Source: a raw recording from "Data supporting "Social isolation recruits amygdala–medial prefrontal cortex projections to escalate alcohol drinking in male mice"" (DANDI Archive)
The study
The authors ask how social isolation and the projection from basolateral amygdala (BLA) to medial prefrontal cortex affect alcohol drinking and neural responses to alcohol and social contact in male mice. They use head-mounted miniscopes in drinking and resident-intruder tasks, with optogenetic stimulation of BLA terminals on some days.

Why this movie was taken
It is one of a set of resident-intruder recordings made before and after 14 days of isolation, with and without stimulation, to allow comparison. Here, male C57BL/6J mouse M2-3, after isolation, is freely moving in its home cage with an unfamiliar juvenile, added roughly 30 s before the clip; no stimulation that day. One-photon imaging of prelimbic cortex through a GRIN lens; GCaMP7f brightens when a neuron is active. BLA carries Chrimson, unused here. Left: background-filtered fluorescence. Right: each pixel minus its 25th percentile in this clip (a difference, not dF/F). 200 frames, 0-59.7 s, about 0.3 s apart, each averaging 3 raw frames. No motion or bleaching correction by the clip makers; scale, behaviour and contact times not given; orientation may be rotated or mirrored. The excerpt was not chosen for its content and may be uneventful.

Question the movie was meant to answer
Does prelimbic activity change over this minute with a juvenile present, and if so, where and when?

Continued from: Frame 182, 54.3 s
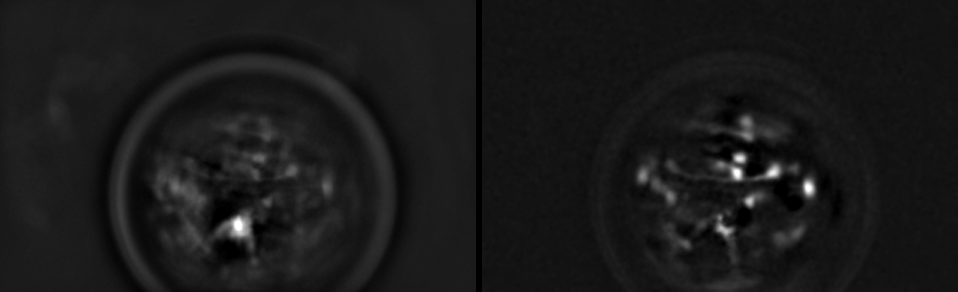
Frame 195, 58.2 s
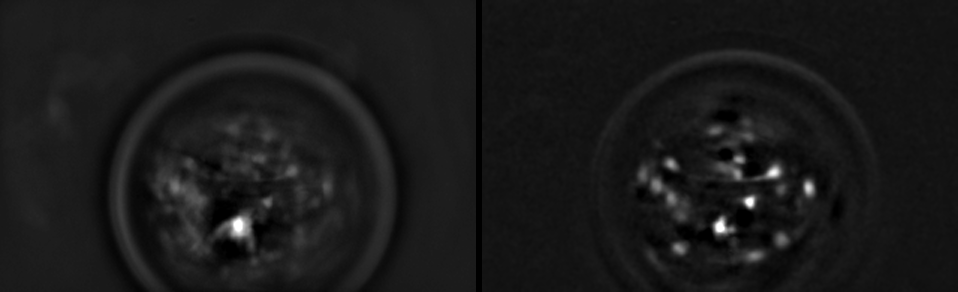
Activity passes from the upper central prelimbic pair to other cells, and the ensemble stays broad. The inner neuron and its neighbour both fade, the neighbour from about 54.9 s. The outer neuron stays bright to about 57.0 s, then eases. On the near side, a neuron brightens by 55.5 s and the lower compact cell by 55.5-56.4 s. Both climb over about two seconds in place, so they were probably recruited by repeated spiking.

The thin process now runs between the near-side and outer neurons. Its middle stretch also lit with the outer neuron at 40-49 s, when the near-side neuron was silent, so that stretch probably belongs to the outer neuron; the near-side end may be the other cell's process overlapping it.

The central neuron dips until 56.1 s, then brightens sharply to 58.2 s, which fits renewed firing. Beyond the outer neuron, a dark site gives way to a weak cell by about 56-57 s; that neuron was active at the start and near 13 s, so it is probably leaving its resting state again. Two lower-margin cells also emerge from about 57 s, and a near-margin neuron from about 57.6 s. The resting-bright structure strengthens over two seconds before the 58.2 s rim shift, so activity there is possible, though displacement remains likely.

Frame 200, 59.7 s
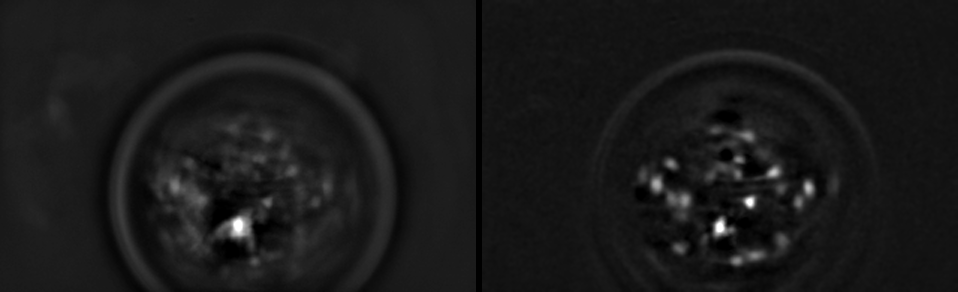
The ensemble is broad again as the clip ends, with about 15 bright sites, while the central neuron stays strong, probably through continued spiking. At the near margin, one neuron goes on climbing until about 59.1 s and then levels off. It had begun by about 57.6 s and already outshone its slowly fading neighbour at 58.2 s, so two independent time courses explain the pair as well as a handoff. The soma at the bright end of the thin process eases down, and the process weakens with it, which fits falling calcium in a connected dendrite.

A second lower-margin cell strengthens steadily, and an upper cell brightens from 59.4 s. A cell next to the lateral site more than doubles, and the small round cell beside the bright far-side one starts to return; both were active earlier in the clip. The dark patch below the central neuron fills in slightly.

Across the minute, activity changed through local, staggered turnover in which many neurons came back more than once. The number of bright sites was not constant: it was lowest between about 37 and 52 s and recovered afterwards. Whether the juvenile drove any of it cannot be determined without contact times.

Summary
Prelimbic neurons take up calcium when they spike, and GCaMP7f reports recent firing with a lag. Throughout the minute a sparse ensemble was active and its membership kept changing. Signals rose over about one to several seconds and fell with a half-time of about 4-5 s (range 2.4-13 s), far slower than the indicator itself (about 0.3 s in fly neurons, PMC10060165). Slow falls were general, and also seen in other mice of this dataset, so they mark the end or slowing of firing but not its rate. About 12-15 of 54 measured sites were bright during the first 25 s. Two upper central neurons dominated at 10-18 s, another pair near 30 s, and a different pair at 44 s, one with a long thin process. Bright sites fell to about 7 by 30 s, rose to 13 at 35 s, stayed low at about 7-9 from 37 to 52 s, and recovered to 11-15 by 54-60 s. Many cells came back: one central neuron was active around 6 s, from 16 to 26 s, and again from 48 s; the inner 30 s neuron was the outer cell of the 10-18 s pair. Shifting excitation and local inhibition could produce this turnover, but neither was visible.

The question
The movie answers this partly. Prelimbic activity did change, mostly cell by cell: the 0.0, 13.8, 30.6, 44.4 and 59.7 s frames show different active sets. The clearest changes were in the central and upper field, especially at 8-11, 16-22, 27-35 and 40-55 s, with later activity on both sides. On top of this, the number of bright sites roughly halved between 37 and 52 s and then recovered. Onsets were no more clustered in time than chance, so I see no clear common event, although the background filter could hide a uniform change. The lens rim moved much more than the tissue, which shifted by less than a tenth of a soma's width. Most changes are therefore real; the resting-bright lower structure, with its steep edges, is the unreliable part. The movie cannot show whether the juvenile caused any change: there are no contact times and no pre-juvenile baseline. One animal cannot show an effect of isolation or stimulation, and a similar mid-clip dip occurs in this mouse's pre-isolation clip.

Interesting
1. Thin processes brightened with somata at 8-12 s and at 39-50 s, and the second path lit again at 52-59.7 s. In both first episodes process and soma started within a frame of each other and the process faded sooner (half in 1.8 against 3.6 s, and 3.0 against 4.8 s). They are probably apical dendrites loaded by back-propagating spikes or synaptic input; somatic calcium is also slower than dendritic in visual cortex (PMC6974354). If so, the somata were still bright after much of the firing had ended. I am fairly confident they are neuronal, less so of the owner near 54-60 s. Sparse labelling with faster two-photon imaging would test this.

2. Close neighbours traded places (15-18, 24-26 and 52-54 s), and nearby sites opposed each other more often than shuffled positions predict (about 37% of pairs against 24%). This could reflect local competition through interneurons. However, the background filter leaves a dark surround around every active cell, which could create some of it, and the falling cell often began to fade first. My confidence is low. Repeat the test on unfiltered, demixed traces, then silence interneurons.

3. Dark soma-sized sites were mostly neurons active at other times, such as the central neuron before 46 s and the inner 30 s neuron at 59.7 s. Because each site is compared with its own 25th percentile, a cell that is bright for much of the minute looks dark when it rests. This does not show paused ongoing firing. Raw traces and electrophysiology would be needed to show real suppression.

